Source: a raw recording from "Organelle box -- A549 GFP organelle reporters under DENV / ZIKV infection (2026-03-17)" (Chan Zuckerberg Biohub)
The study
Live human lung adenocarcinoma A549 cells, each well carrying one GFP-tagged marker (NPM1, H2BC21, ACTB, SLC3A2 or G3BP1), were imaged in 3D by spinning-disk confocal every 6 h in two uninfected wells, one dengue-infected and one Zika-infected condition.

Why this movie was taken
It is one field of many in a systematic collection and was not chosen for what it shows, so it may be uneventful. It comes from dengue-infected well C4 (9 fields with this marker; 17 uninfected fields in wells A4 and B4). Left: GFP-tagged SLC3A2, a plasma membrane marker, as a maximum projection that may not span the whole cell depth, gamma 0.7, fixed contrast, brightest parts possibly saturated. Right: label-free phase reconstructed from brightfield, one plane. Scale 0.353 µm per pixel. Five frames, at 0, 6, 12, 18 and 24 h after the first; filming began a few hours after virus was added, exact delay and dose not given. No channel reports which cells are infected. Cells can move, divide or detach unseen between frames. Bleaching, drift and focus are uncorrected; fields of one well may overlap and are not independent replicates.

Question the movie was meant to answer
Do the SLC3A2-GFP signal, cell shape or cell number change over 24 h in the dengue-infected well, and does any change differ from uninfected fields?

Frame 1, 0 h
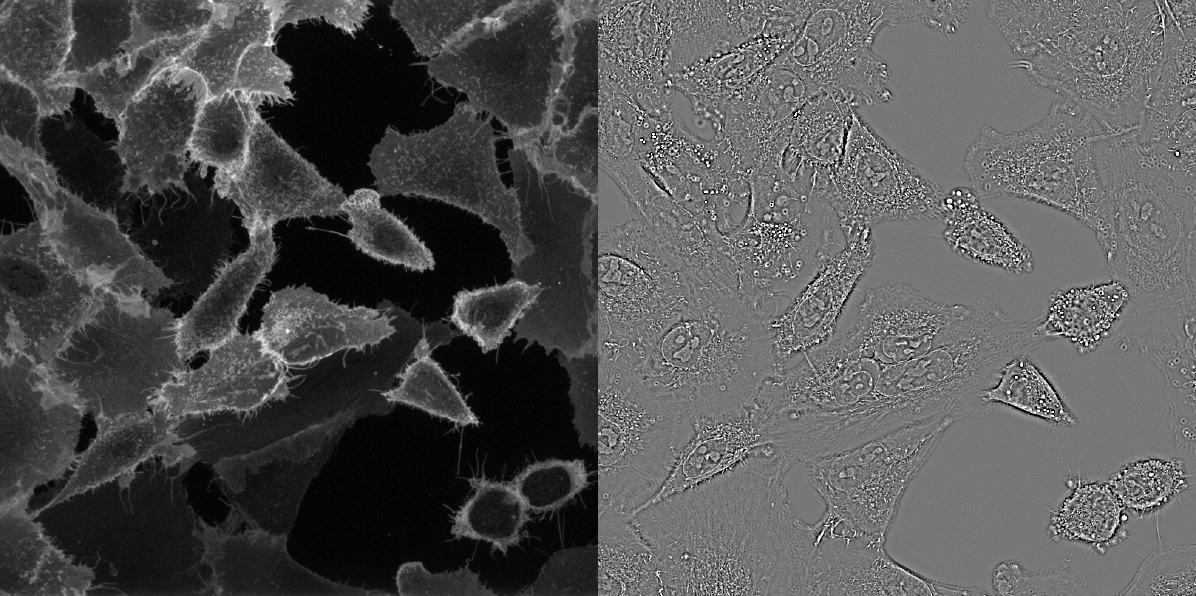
These A549 cells, an epithelial line from a lung adenocarcinoma, carry GFP on SLC3A2 (CD98 heavy chain). From other work, SLC3A2 is made in the ER, travels through the Golgi to the plasma membrane, escorts amino acid transporters such as LAT1, and binds integrin β tails, linking nutrient uptake to adhesion. Dengue virus enters by endocytosis, then translates, replicates and assembles on ER membranes, so infection could disturb SLC3A2 delivery, adhesion or survival. The experiment asks whether any of this appears over 24 h.

At this first time point the cells form an incomplete, partly overlapping sheet with bare substrate between groups. SLC3A2 marks the cell surface, outlining edges, contacts and fine filopodia or retraction fibres, with small puncta that may be surface folds or endosomes. Broad, thin cells are dim, while compact cells are bright-rimmed, probably because projection stacks more membrane there, though expression may also differ. Most spread cells keep clear nuclei and nucleoli in phase. A few cells are already compact and granular: one carries a cluster of blebs, and two touching rounded cells could be recent daughters or poorly attached. With no infection reporter and only hours since virus addition, these shapes cannot be assigned to dengue; they are the baseline.

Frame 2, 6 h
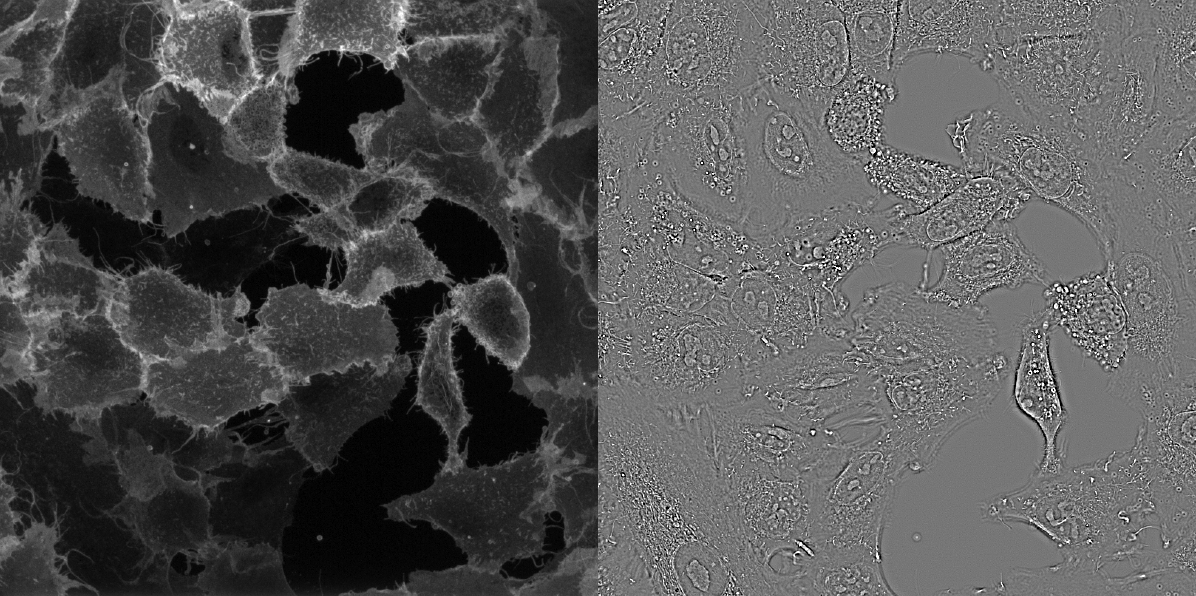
The cells have migrated and spread, rearranging the patchy sheet rather than breaking it up. Broad cells in the middle now abut along SLC3A2-rich borders, and a chain of cells crosses what was the large upper gap, leaving smaller openings. Long membrane threads trail from several edges, probably retraction fibres left as adhesions held while the cell body moved. Such remodelling is ordinary for subconfluent A549 cells and implies working actin and integrin adhesion.

SLC3A2 still outlines surfaces and contacts, with no evident intracellular build-up or general loss, so surface delivery is not visibly blocked. One compact cell beside the upper gap shows many small dark pits in its SLC3A2 signal and is densely granular in phase, probably vacuoles or lipid droplets indenting or displacing membrane. The blebbed cell and rounded pair are no longer recognisable; they may have spread, moved or detached, and a spread cell now lies near the pair's former place. Nothing here identifies a dengue effect.

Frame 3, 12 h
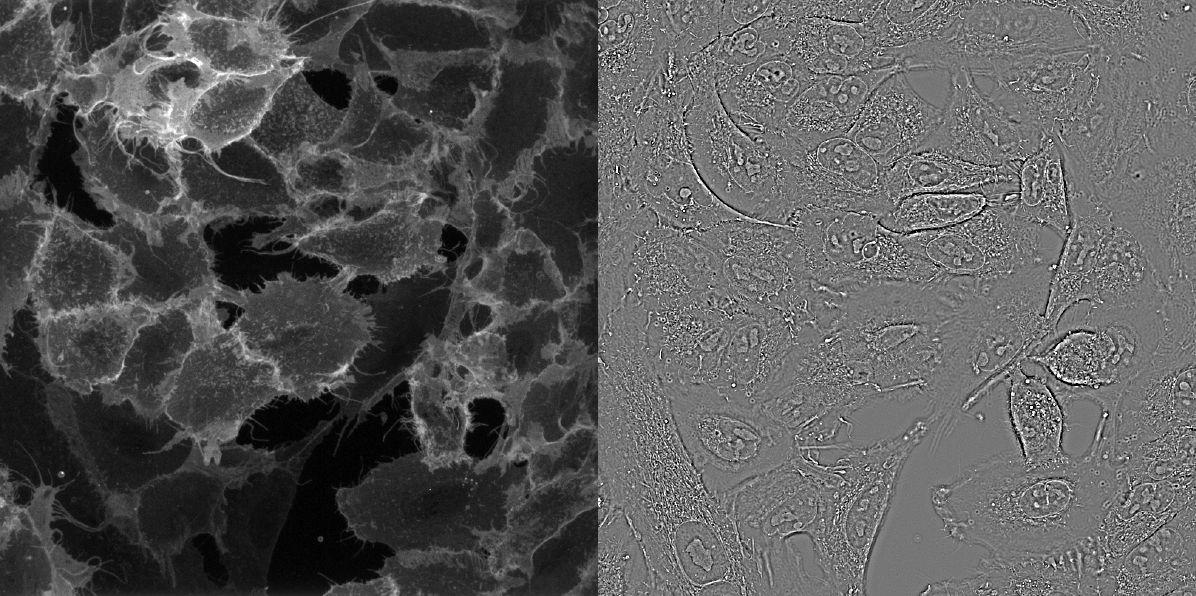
The cells keep migrating and spreading into free space. SLC3A2-outlined cells now occupy most of the former upper gap, and bare substrate has fallen to about 5% of the field from about 10% at 6 h, mostly one large opening below. Spreading and movement can explain this without division; no mitotic figure is evident, although two small, closely apposed nuclei in one compact cell or pair could be recent daughters. Toward the upper left, cells crowd and overlap in a bright patch, where the SLC3A2 signal averages about 1.6 times its 6 h level, with long curled membrane threads lying across neighbours. These are probably retraction fibres or trailing edges, and stacked membranes may account for much of the brightness.

SLC3A2 still marks edges and surface folds, so surface delivery looks intact. The pitted cell cannot be identified; cells near its former position look flatter with clear nuclei, which fits either recovery or replacement. Compact, granular cells persist at lower right, partly overlain by neighbours' lamellae, without a clear spread of damage.

Some cells carry almost no SLC3A2-GFP: between the crowded patch and the broad central cells, a cell with a clear nucleus and nucleoli in phase lies where the signal is barely above bare substrate. Low tagged expression probably explains this, so a dark area in SLC3A2 need not be a gap. Nothing here separates dengue from ordinary remodelling.

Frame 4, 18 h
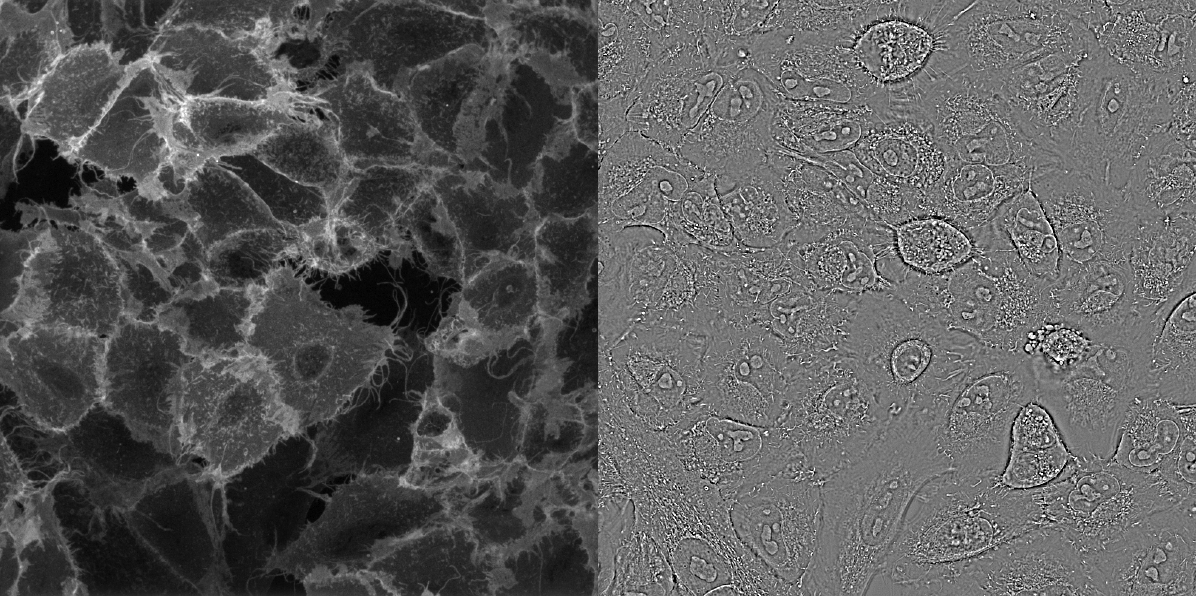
The cells have all but closed the sheet by spreading and overlapping. Thin, low-SLC3A2 cells with clear nuclei now occupy most of the lower opening, and the crowded upper-left patch has partly dispersed into flatter, dimmer cells, supporting stacked membrane as part of its earlier brightness. Short, ragged lamellae overlap where nearby gaps narrowed. The dark area that remains near the centre holds a nucleated cell in phase, so it is a cell with very little SLC3A2 rather than bare substrate.

Two cells in the upper half have instead rounded up, with fine fibres radiating from their edges. Unlike their neighbours, neither shows a nuclear outline or nucleoli in phase, and the upper one has a dense band across its middle that could be a metaphase plate. This favours mitosis, in which cells dismantle focal adhesions and stay tethered by retraction fibres (PMC9106588), though early detachment is not excluded without a DNA marker. Division may therefore be adding cells as migration fills gaps.

Near the compact cells at lower right, one is shrunken and covered in blebs, possibly dying. Compact, granular cells also occur in uninfected fields, so dengue cannot be blamed.

SLC3A2 remains at surfaces and contacts. One spread cell shows a rimmed dark oval matching its sharply outlined nucleus; the rim could be membrane draped over it or some perinuclear SLC3A2. Similar ovals occur in uninfected cells. There is no field-wide internal retention.

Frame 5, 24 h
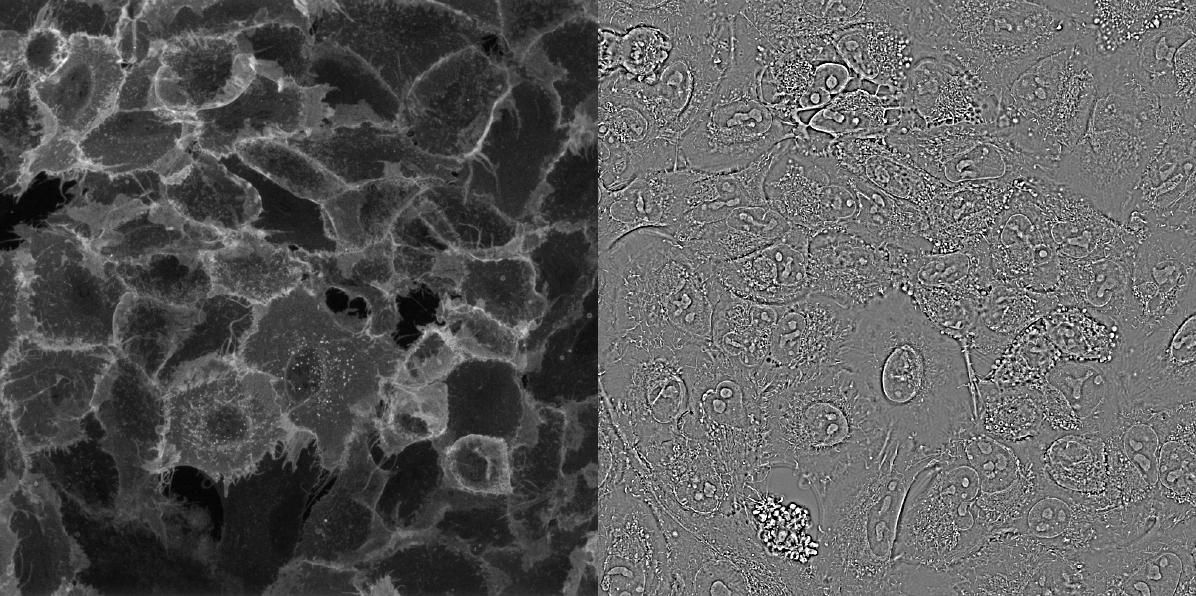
The cells now cover almost the whole field, and SLC3A2 still outlines borders and ragged lamellae across it. The broad central cell has spread further, losing most of its trailing fibres, and carries several times more bright SLC3A2 puncta around its nucleus than at 18 h; its left neighbour shows a few more. These are probably endosomes or lysosomes holding internalised SLC3A2, though secretory carriers or surface clusters remain possible. The change is confined to one or two cells, so neither general internal retention nor a dengue effect can be inferred.

The two rounded cells seen at 18 h are no longer round. Flatter cells with nuclear outlines occupy their places, which fits completed division, favoured by their mitotic look, or respreading more than death, but daughters cannot be traced. Two other rounded, touching cells have appeared at the upper-left edge, rimmed by SLC3A2, granular and partly blebbed; they could be finishing division or losing adhesion.

Compact, granular cells persist near the former blebbed cell, so its death remains uncertain. A blebbed, fragmented body with only faint, blurred SLC3A2 lies lower down beside a small hole in the sheet, probably a dead cell.

Over 24 h, this field shows remodelling with isolated damage, not a collapsing sheet. Uninfected fields also fill in over the same interval and also contain compact, granular cells, so nothing here stands out as a dengue response.

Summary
SLC3A2 serves nutrient uptake and integrin adhesion at the A549 cell surface (PMC10562705), so its GFP signal traces membrane delivery, edges and contacts. At 0 h the cells formed a patchy sheet with about a fifth of the field bare and several compact, granular cells. By 6 h they had migrated and spread, forming SLC3A2-rich borders and trailing probable retraction fibres. At 12 h most of the upper gap was filled, about 5% of the field was bare, and cells were piled up at upper left. By 18 h that pile had partly dispersed, thin low-SLC3A2 cells had entered the lower opening, and two cells had rounded on radiating fibres without visible nuclear outlines, one with a possible metaphase plate. At 24 h both were replaced by flatter cells, another rounded pair had appeared at the field edge, and the sheet was nearly closed. Visible nuclei roughly doubled, from about 30 to about 60, through division, immigration or both. Damage stayed local: a blebbed cell at 18 h and a fragmented, probably dead body at 24 h. SLC3A2 stayed at surfaces and contacts throughout, with conspicuous perinuclear puncta in one or two cells at 24 h.

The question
Within this field, SLC3A2 shows no general loss or internal retention; mean signal over cell-covered area rose by only about 4 to 9%, and local brightness follows crowding and overlap. Cell shape changes clearly, from isolated compact or spread cells to a tighter sheet, and nuclei roughly double by eye count, although cells cross the field edges. Three uninfected fields from both control wells behave similarly: nuclei become more numerous, bare area falls (two close, one stays about 20% open), and covered-area signal rises by about 5 to 75%, most in the most crowded field. Three dengue fields, including this one, rise by up to about 20%, overlapping that range; this field is the dimmest of the six throughout, from its first frame. Compact, granular cells occur in uninfected fields too. No dengue-specific change is therefore seen. One infected well, few fields, unmarked infected cells, differing starting densities and uncorrected bleaching leave a small or later effect possible.

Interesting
1. The broad central cell gains many perinuclear SLC3A2 puncta between 18 and 24 h. Its local cluster of round spots, 21 by one fixed criterion, was about twice the largest (11) in any other frame of this movie, two other dengue fields or three uninfected fields. Increased endocytosis or lysosomal storage could explain it. I am sure of the puncta, unsure of their identity, and one cell cannot implicate dengue. Test with EEA1, LAMP1 and Golgi markers, plus dengue NS3 or dsRNA staining, across all fields.

2. Bright and very dim SLC3A2 cells lie side by side throughout; at 12 h one nucleated cell is barely above background. An uninfected field also contains very dim cells, so this probably reflects mixed tagging or expression, plus thickness, rather than infection. Test by flow cytometry for GFP and total surface CD98, and by 3D intensity per membrane area.

3. Compact, granular cells keep appearing at right without spreading damage, while the rounded cells at 18 h look mitotic and give way to flat ones. Compaction may therefore be reversible, and rounding mostly division, rather than steps to death. Confidence is moderate for mitosis and low for the fate of compact cells at 6 h sampling. Test with imaging every 5 to 10 minutes, a histone marker, a caspase reporter and an infection reporter.

